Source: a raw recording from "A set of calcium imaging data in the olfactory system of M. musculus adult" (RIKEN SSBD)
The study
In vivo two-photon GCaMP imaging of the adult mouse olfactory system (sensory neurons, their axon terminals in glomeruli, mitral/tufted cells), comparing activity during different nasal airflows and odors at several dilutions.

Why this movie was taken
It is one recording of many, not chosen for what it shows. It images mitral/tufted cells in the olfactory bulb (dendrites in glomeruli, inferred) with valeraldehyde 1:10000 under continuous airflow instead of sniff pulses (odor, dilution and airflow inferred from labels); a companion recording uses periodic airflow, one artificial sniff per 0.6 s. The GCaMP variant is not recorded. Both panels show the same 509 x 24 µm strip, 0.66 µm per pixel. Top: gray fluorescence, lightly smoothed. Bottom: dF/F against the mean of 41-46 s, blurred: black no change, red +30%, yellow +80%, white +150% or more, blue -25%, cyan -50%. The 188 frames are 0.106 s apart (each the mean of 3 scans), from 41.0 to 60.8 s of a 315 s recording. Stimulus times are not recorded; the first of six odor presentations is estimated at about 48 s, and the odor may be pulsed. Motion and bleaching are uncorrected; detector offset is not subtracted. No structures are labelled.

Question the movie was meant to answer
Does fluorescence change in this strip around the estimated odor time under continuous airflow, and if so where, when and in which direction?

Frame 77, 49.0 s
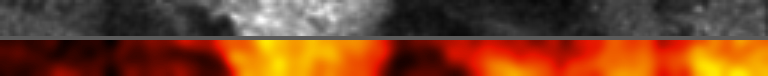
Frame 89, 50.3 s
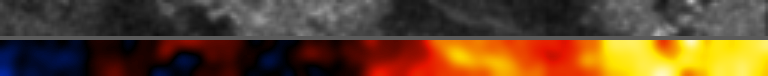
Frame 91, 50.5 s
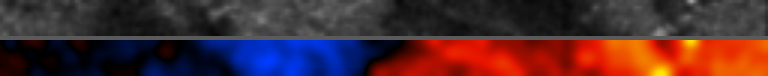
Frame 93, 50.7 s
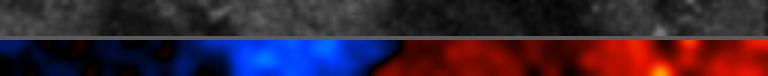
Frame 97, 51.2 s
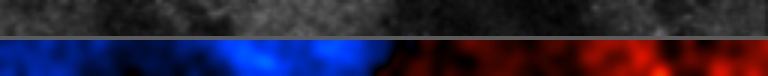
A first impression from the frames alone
Two co-excited glomeruli leave the same stimulus in opposite directions for about 5 s. Frames: both patches start in one 0.1 s frame and share two peaks. The bright one then falls to about 26% below its mean and stays mostly low until about 55.5 s, while the far one stays about 8-20% above. Uniform bleaching, a gain change or a general brightness loss cannot give opposite signs. Knowledge: periglomerular and short-axon cells can inhibit output neurons, and lasting receptor input can keep dendritic calcium raised. Inference: the glomeruli may differ in the balance of late excitation and inhibition, so their difference code could carry odor information long after the burst. Only one presentation is shown.

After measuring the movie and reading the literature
After a smell, two glomerular patches diverge for seconds
In one recording, two patches of smell-processing tissue that fired together to an odor puff then parted, one dipping below its resting brightness for about three and a half seconds and the other staying raised for about five; in one companion recording with sniff-like airflow the split was smaller and shorter.

What could not be tested comes first: no receptor-terminal images, drug, blank air, airflow trace or repeat presentation is available, so cause and coding are inference. Presentation count is one per movie.

Seen: a puff of valeraldehyde under steady airflow excites a bright glomerulus and a far dim field about 250 µm away within the same 0.1-s frame, with shared peaks. The bright one then falls to -41% at 50.9 s with display black as zero, or -23% on average in the movie's colour scale. The far field stays raised, +0.45 at 51.4 s and +0.19 at 54.9 s. From 50.6 to 53 s, 30 of 30 bright blocks and 27 of 27 far blocks exceed every pre-odor window. Both traces stay outside their pre-odor range until 53.9 s; over 54.2-56 s only far does. So the split is solid for about 3.4 s; 5 s holds only for its sign.

In the companion movie of the same strip, with one sniff per 0.6 s, early opposite signs repeat (bright 30 of 30, far 23 of 27 blocks) but the bright mean is back by 52.4 s and the far excess is small (+0.08). Far peaks were similar, so slow indicator decay alone is unlikely to make the long tail. Sniff-driven swings may mask part of the dip: troughs remain somewhat deep.

Against a purely odor-linked reading, the two patches already anticorrelate weakly without odor (r -0.33, p 0.016), which could be circuit activity or slight axial movement. It predicts only about a fifth of the far excess and has a different map in far. Averaging three scans or showing an excerpt cannot create opposite signs lasting seconds; the black level alters percentages, and a 20-s excerpt hides the other five presentations. Lateral drift, bleaching and clipping do not explain it. The gap shares the far tail, so the far side may be a broad field, not one glomerulus.

Inferred: adaptation or inhibition lowers resting activity in the bright glomerulus while residual odor keeps exciting the far field. The first reader's inhibitory balance is possible; published dual imaging instead found suppressed mitral/tufted calcium nearly always with reduced glutamate input.

Known: post-odor suppression of responding glomeruli and seconds-long odor states are published (PMC13066794), as are slow glomerulus-specific returns (PMC8059884). What is left is one pair and an airflow contrast from one presentation each. The probable source paper could not be opened.

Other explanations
Rivals overlap, so the figures need not sum to 100%.
1. GABA inhibition of bright with sustained excitation of far (the first reader's idea; about 35% as a main contributor). For: left and dim regions also dip about 8% at 51.4 s. Against: PMC8059884 found suppressive M/T calcium nearly always with reduced glutamate. Untested here.
2. Axial motion/focus as a contributor to the opposition (about 15%; as the whole, about 5%). For: pre-odor bright/far anticorrelation; image correlation with baseline falls to 0.89 after the burst; a dot-like landmark brightens 0.096 to 0.126. Against: lateral shift 0.45 px or less after the burst, predicted far change far too small, far map unlike the mode (r 0.05), dip repeats in the second movie.
3. Slow indicator decay alone for far (about 10%). Against: periodic tail much smaller with similar peak; one exponential fits poorly.
4. Rhythmic sniff drive hides the offset in the periodic movie (about 30% for the between-movie difference). For: bright troughs still reach -0.37 against -0.23 before odor and later stay slightly deep (-0.30, -0.28), crests rise to +0.25 against +0.19.
5. Out-of-focus light or one broad field: gap shows the same positive tail (30/30 blocks right sign), so 'two glomeruli' is not shown for the far side.
6. Bleaching, gain, clipping, display (under 2% as the whole): opposite signs survive detrending; clipping is confined to the burst.
7. Hemodynamics (about 3%): does not give the far rise; inference from established knowledge.

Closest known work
Nearest: PMC13066794 (passages opened). Mouse M/T glomerular dendrites, two-photon GCaMP6f: ON responders are suppressed after odor and other glomeruli become active; odor decodable 10-15 s after 1-s odors. Same: post-odor suppression of an ON responder and a seconds-long state. Differs: here a second ON-responding field stays positive. Left as new: that one pair, and its difference between steady and sniffed air, 1 presentation each.
PMC8059884 (passages opened): same odor gives glomerulus-specific glutamate dynamics, including slow return after offset; suppressed M/T calcium with reduced glutamate. Covers the far tail.
PMC13116878 (passages opened): stable glomerulus-specific resting activity, partly airflow-driven. No post-odor dip in passages read.
PMC6597857 (passages opened): seeing suppression with GCaMP depends on baseline activity.
PMC3578271 (passages opened): OFF and inhibited juxtaglomerular cells; the inhibited ones tested were continuously active.
PMC11908152 (passages opened): covarying excitation and suppression across M/T glomeruli, with concentration.

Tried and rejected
- Lateral motion: rejected; known-shift control 1,2 px recovered as 0.85,1.98; first attempt failed on a library argument.
- Fluctuation test for lost tonic firing: inconclusive.
- Brightness-scaling map as evidence for tonic loss: withdrawn as specific evidence, because ongoing fluctuations give the same map.
- Ongoing anticorrelation as the whole explanation: rejected on size and far map, kept as a contributor.
- Full 5 s for both patches: narrowed; bright is within its pre-odor range over 54.2-56 s.
- 'Far tail vanishes under sniffing': corrected; it is small but above the pre-odor range to about 56 s.

